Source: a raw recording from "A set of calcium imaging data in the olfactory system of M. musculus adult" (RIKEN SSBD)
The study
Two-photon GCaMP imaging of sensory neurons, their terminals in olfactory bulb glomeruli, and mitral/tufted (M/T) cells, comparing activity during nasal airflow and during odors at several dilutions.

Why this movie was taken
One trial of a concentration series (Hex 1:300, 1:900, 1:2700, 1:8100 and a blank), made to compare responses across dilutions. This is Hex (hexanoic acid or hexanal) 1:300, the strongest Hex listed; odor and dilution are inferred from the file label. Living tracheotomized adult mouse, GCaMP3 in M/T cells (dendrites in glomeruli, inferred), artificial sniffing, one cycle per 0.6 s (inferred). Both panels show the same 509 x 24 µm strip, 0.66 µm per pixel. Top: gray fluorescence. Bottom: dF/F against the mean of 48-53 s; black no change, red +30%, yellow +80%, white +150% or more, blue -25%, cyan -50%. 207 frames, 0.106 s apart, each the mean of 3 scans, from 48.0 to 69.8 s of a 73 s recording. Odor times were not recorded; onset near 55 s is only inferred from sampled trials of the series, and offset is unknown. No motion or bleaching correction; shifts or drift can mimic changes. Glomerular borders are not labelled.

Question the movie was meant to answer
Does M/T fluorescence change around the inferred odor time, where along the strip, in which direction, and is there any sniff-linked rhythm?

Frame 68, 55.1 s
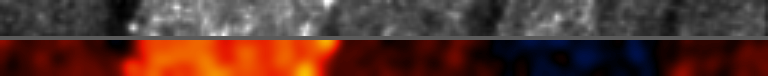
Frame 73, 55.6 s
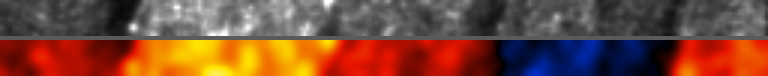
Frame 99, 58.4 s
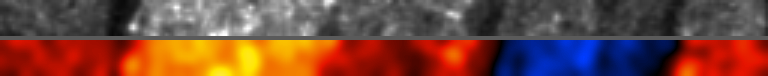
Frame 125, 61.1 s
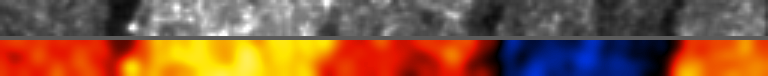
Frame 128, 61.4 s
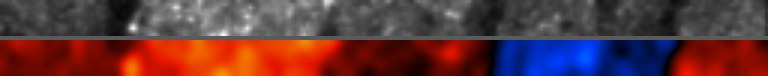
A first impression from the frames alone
Loss of sniff rhythm and lowered calcium level separate: rhythm returns within about a sniff, the level stays low. Frames: during odor this patch sits about 10-16% below baseline with its swing flattened from about 9% to 2% either way. At odor end the swing returns almost at once (-20% at 61.4 s, -12% at 61.7 s, just under -20% at 62.0 s, -11% then -20% by 62.6 s), while the mean stays low to 69.8 s. Troughs after odor are deeper than anything during it. Inference: a fast odor-tied process may cancel the airflow modulation, such as tonic inhibition or saturated or blocked receptor input, while a slower process lowers the level. Stray light from the excited patches could hide the true depth during odor, and drift could hold the late level low.

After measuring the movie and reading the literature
Rhythm and level recover partly; separate causes unproven
In one mouse brain patch that an odor quiets, the breathing-linked flicker and the overall calcium level both fall and both return only partly; whether they need two separate causes depends on how much stray light is subtracted, which this recording cannot settle.

The bright patch is probably a glomerulus whose M/T dendrites follow the airflow. Before odor its calcium swings with each artificial sniff (1.67 Hz) by 15% either side in the linearized gray panel. Under 1:300 the swing falls to 3% and the level drops. The same suppression and flattening, followed by incomplete return of both, is seen in 4 of 4 odor trials and not in the one blank. All are one mouse and one field, with one trial per dilution.

The reader's quoted values are right, but two words need narrowing. The rhythm returns 'almost at once' only to half its size and ends near 63%. The level does not simply stay low: it goes from -22% to about -15%.

Does this need two processes? The decisive measurement is missing: how much light from excited neighbors reaches the patch. Uncorrected, amplitude recovers more completely than the mean in 8 of 8 region-trials. With half of the neighboring gap's change removed and blank drift corrected, 2 of 8 keep a split with an interval above zero; with full removal and the same drift correction, 1 of 8 does and 4 of 8 reverse. In the movie the idea came from, the split is gone at half weight.

Against my preferred single process, the weakest odor keeps a small split in 2 of 2 regions at every setting, as large as a simulated extra slow drop of about 4-8%. A model fitted on that trial also predicts this movie poorly without gap light and imperfectly with it, and free fits leave the patchA mean 2-4% too high just after odor in 4 of 4 trials. Yet the held-out late level here lies above, not below, what a single process predicts, which is not what a selective slow depression would do.

The level lags the rhythm at onset in 8 of 8 region-trials. At offset it does so in 7 of 8 raw and 5 of 8 after full subtraction. A slow calcium sensor gives similar lags in simulation, so a lag alone is no evidence for a second process. The late deficit is also partly shared: the excited far patch ends 11-14% low.

Seen: flattening, suppression, partial return, the raw split. Inferred: one reduced input, sensor lag and scatter. Untested: receptor block, presynaptic or lateral inhibition, and focus. Published imaging shows suppressed M/T calcium usually accompanies suppressed glutamate input (PMC8059884), making this an ordinary kind of response. The likely source paper could not be opened.

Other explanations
1) Two processes: fast loss of rhythm plus a separate slow lowering (first reader). About 0.25. For: raw split 8 of 8; residual split in 1:8100 in 2 of 2 regions; deeper post-odor troughs. Against: in the movie it was proposed from, it disappears at half gap plus blank correction and the held-out late level is above prediction.
2) Regional post-odor decline or focus drift keeping the level low. About 0.12 as main cause of any slow part. For: the excited far patch and gap2 also end 11-14% low in the odor trials, left, mid and gap mostly within 5%. Against: in-plane shift tiny, blank falls 2-6%. Focus could not be tested. It may be the slow part in rival 1.
3) Stray rhythm cancels or imitates the patch rhythm. About 0.03. Half or full subtraction leaves 2.8-4.1% in patchA during odor, far below 15%; at 61.35-62.55 s the rhythm has the patch's own phase (-66, pre -64 deg) rather than the far patch's -22. In patchB full subtraction leaves 6.2%, so the flattening there is less certain.
4) Valve/airflow change as in the blank. Minor: joint dip, full return.

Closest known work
Nearest opened: PMC8059884 (passages). Same: suppressed M/T glomerular calcium, nearly always with suppressed glutamate input; respiratory coupling that differs with odor and glomerulus. Left as new: only a one-mouse example in which airflow rhythm in a suppressed glomerulus flattens and returns incompletely after odor; the passages read do not compare recovery of rhythm and mean.
PMC6597857 (passages): inhalation-linked M/T suppression under artificial inhalation, including to clean air; single inhalations, GCaMP6f.
PMC7378796 (passages): sniff-locking seen in M/T GCaMP6f with 75-100 ms delay relative to spikes, attributed to kinetics.
PMC11908152 (passages): more excitation goes with more suppression across M/T glomeruli; no rhythm comparison seen.
PMC7335155 (passages): antagonism and inhibitory responses in sensory neurons.
PMC4585128 (not opened, abstract): after prolonged odor, smaller glomerular responses from reduced peripheral input.

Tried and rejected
My earlier statement that the split is confined to strong trials: withdrawn, since 1:8100 keeps a small one. My earlier reading that lost amplitude predicts the late level: loosened, since with a held-out lag model the 1:300 late level is 2-7% too high. Absolute brightness across movies: not used, the display may be scaled per movie. No-lag amplitude model: poorer (R2 0.81 against 0.96 with lag and gap, 1:300 patchA). Small post-odor phase delay (about 20 deg in patchA, 5-10 deg in blank): not pursued.

COULD PROCESSING PRODUCE IT? Averaging of 3 scans leaves about 5.7 samples per sniff and the sliding window is about 1 s, so lags under about half a second are imprecise; the same window was applied to the simulation. Fixed 48-53 s baseline and uncorrected drift can lower the late mean; blank correction changes the split by 0.03-0.25 where gap is not subtracted. The 4 um blur affects the dF/F panel only at patch edges. None of these produces the rhythm loss. Searches exhausted.

